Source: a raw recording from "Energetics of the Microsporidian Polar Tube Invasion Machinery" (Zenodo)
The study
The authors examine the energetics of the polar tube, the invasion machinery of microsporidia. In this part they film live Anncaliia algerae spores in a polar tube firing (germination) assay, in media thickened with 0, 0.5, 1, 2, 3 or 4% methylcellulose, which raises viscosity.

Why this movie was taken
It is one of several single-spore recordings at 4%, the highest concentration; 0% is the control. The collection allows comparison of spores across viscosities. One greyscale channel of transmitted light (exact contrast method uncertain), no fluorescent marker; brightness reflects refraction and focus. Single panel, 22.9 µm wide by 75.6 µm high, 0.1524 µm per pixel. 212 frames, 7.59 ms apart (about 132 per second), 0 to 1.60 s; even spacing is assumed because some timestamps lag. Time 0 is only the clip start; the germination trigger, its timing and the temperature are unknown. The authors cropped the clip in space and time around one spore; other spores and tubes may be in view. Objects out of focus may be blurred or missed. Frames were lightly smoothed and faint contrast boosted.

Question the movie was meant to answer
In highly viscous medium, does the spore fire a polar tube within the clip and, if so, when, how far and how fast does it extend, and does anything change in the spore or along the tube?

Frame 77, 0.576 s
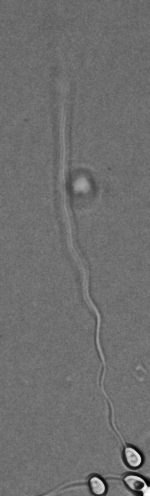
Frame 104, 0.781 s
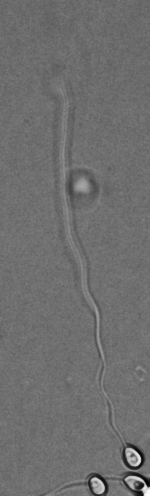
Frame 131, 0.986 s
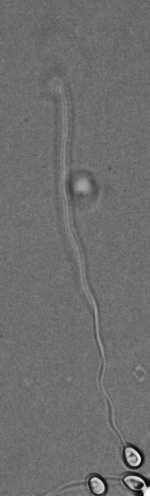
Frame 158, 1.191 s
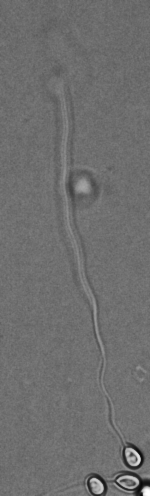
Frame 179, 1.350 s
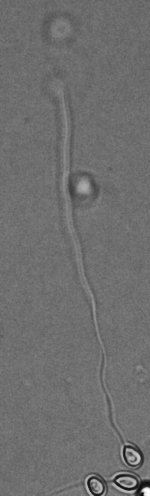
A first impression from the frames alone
The probable sporoplasm emerges abruptly about 0.75 s after forward reach ends. Forward reach stops at about 0.52 s. A round body then appears between 1.274 and 1.297 s, about 64 µm from the apex, at nearly its lasting size, and it stays there. No bulge is seen travelling up the tube. Other work on a related species describes a static phase between elongation and emergence. A long wait followed by release within three or four frames looks more like a threshold event, such as a tip opening or a plug giving way, than steady outflow. That reading is inference. The wait also includes hook formation, so hidden eversion may fill part of it. A single spore in 0% medium was reported with a similar wait, so viscosity need not be the cause.

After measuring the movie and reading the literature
Parasite cargo appears after a known pause
After shooting out its tube, this parasite spore waits about 0.7 seconds before a round blob, probably its infectious contents, appears at the tube's far end within about 40 thousandths of a second; a wait of this length was already measured in the same species, and what ends it is not tested here.

Microsporidia inject their cell contents through a tube that they fire from the spore. The tests that would settle how release is triggered (a cargo label, depth imaging and true tube length) cannot be run on these clips.

What is seen: in this 4% methylcellulose recording, forward reach largely ends at 0.50-0.60 s. A round body appears at the far end at 1.28 s, going from 7% to 81% of its late contrast in four frames, or 10-90% in 38 ms, with no frame splice. The first reader's observation is real.

Two refinements matter. The wait is not quiet: a strongly blurred loop beyond the visible hook changes shape until the body appears on it, with motion above background. Averaging did not create the loop, which is visible in two-frame averages too. Second, nearby spores change focus together from frame 157 to 170, just before the body appears. The body rises as that shift ends while the distal sphere barely changes, so focus is an unlikely cause, but it forbids reading spore changes as buckling.

The body is probably sporoplasm. All five other movies opened show a wait and then a distal body, one very faintly, and in 4% spore 8 it inflates on the tube's tip. Tube contrast drops at that time in three of four movies measured, but not in the proximal tube here, and one bystander also drops in 4% spore 8, so emptying is not shown.

The wait occurs at 0% and 0.5%, so high viscosity is not required. Whether it lengthens the wait is untested; the two longest, about 1.5 s by eye, were at 4%.

Abruptness is not general. Only two of six movies rise in under 40 ms (this one and 0%). One jumps and then keeps growing, one takes 144 ms, one grows in two stages and one is slow and faint. The tip changes shape during the wait in five of six; at 0% it is nearly still. Arrival of cargo, a late pressure step and tip opening all remain possible.

The core is already in print. The same species has a measured static phase of 790 ± 360 ms, a hook and round cargo at the end. The source paper repeats the three phases, calls final expulsion abrupt and models threshold mechanisms. A review states the delayed tip-opening hypothesis. Left over, and absent from the passages I read, are tip movement during the static phase and varied body growth.

Verdict: a confirmed example of a known event, with a published hypothesis this movie does not test.

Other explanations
1. The distal tube keeps everting or rearranging out of focus, so the wait is partly hidden elongation: about 50% for some contribution, compatible with the main explanation. For: tip shape changes during the wait in 5 of 6 movies (main; 4% spores 8 and 5; 3%; 0.5%). Against: in 0% spore 7 the loop is nearly still from frame 110 to 240. Shape change is not elongation; tube length was not measured.
2. Body inflated gradually and became visible through a focus change: about 10%. For: spores change focus at 157-170. Against: the body rises at 169-173 while the distal sphere hardly changes; frames 160-169 show the loop end without a body.
3. Unattached particle drifting in: about 2%. Against: arises in place at the loop end with no approach path, stays, and a distal body recurs in 5 of 5 other movies.
4. Plug or tip opening: untested. For: 2 of 6 rises under 40 ms. Against it as a general signature: 144 ms growth in 4% spore 8; in 4% spore 5 a small body at about frame 334-336 stalls to about 350, then grows to 366.
5. High viscosity creates the wait: unlikely (5%), since it occurs at 0% and 0.5%. Whether viscosity lengthens it is not tested: the two longest waits are at 4%, but the main 4% movie is short.

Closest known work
Nearest: PMC7526891 (Jaroenlak 2020), opened in passages. Same species and light-microscopy assay; static phase 790 ± 360 ms, total about 1.6 s, hooked tube end, round cargo appearing and staying attached, nuclei pausing in all seven movies. The sequence and the main movie's duration are the same. What is left: tip movement during the static phase and body growth time, neither reported in passages I read. PMC10942582 (source), opened: abrupt second-stage expulsion with threshold models. PMC10381864 (review), opened: states the hypothesis that the tube end stays closed and its delayed opening explains the pause, or that a second force acts; this is the first reader's idea. PMC10931468, opened in passages: elongation, stasis during sporoplasm passage, then shortening after cargo emergence. PMC10229552, opened in passages: PTP4 and PTP7 only at the A. algerae tube end; no kinetics in passages read. Frixione 1992 (cited in PMC7526891) was not available.

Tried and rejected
A contiguous reach tracker stuck near 4 µm and was replaced by topmost-row detection. Thresholded body area in 4% spore 5 gave only zeros (crop or threshold unsuitable) and its integrated contrast was too noisy (nominal 296 ms, not used), so its two-stage growth is by eye. 3% spore 3 and the tip movement in the other movies were judged by eye. Tube emptying as a label-free marker was dropped as a claim because of the contrary measurements in a check. Spore buckling at emergence in the main movie cannot be claimed because a neighbour changes at the same time.
Could processing have produced it? Averaging can smear a moving tube, but the loop is also seen in two-frame averages and faintly in single frames, and the body is plain in single frames. The nonlinear contrast curve and defocus distort apparent size, so rise times compare contrast, not volume. The authors' crop hides other depths and truncates two clips during growth.

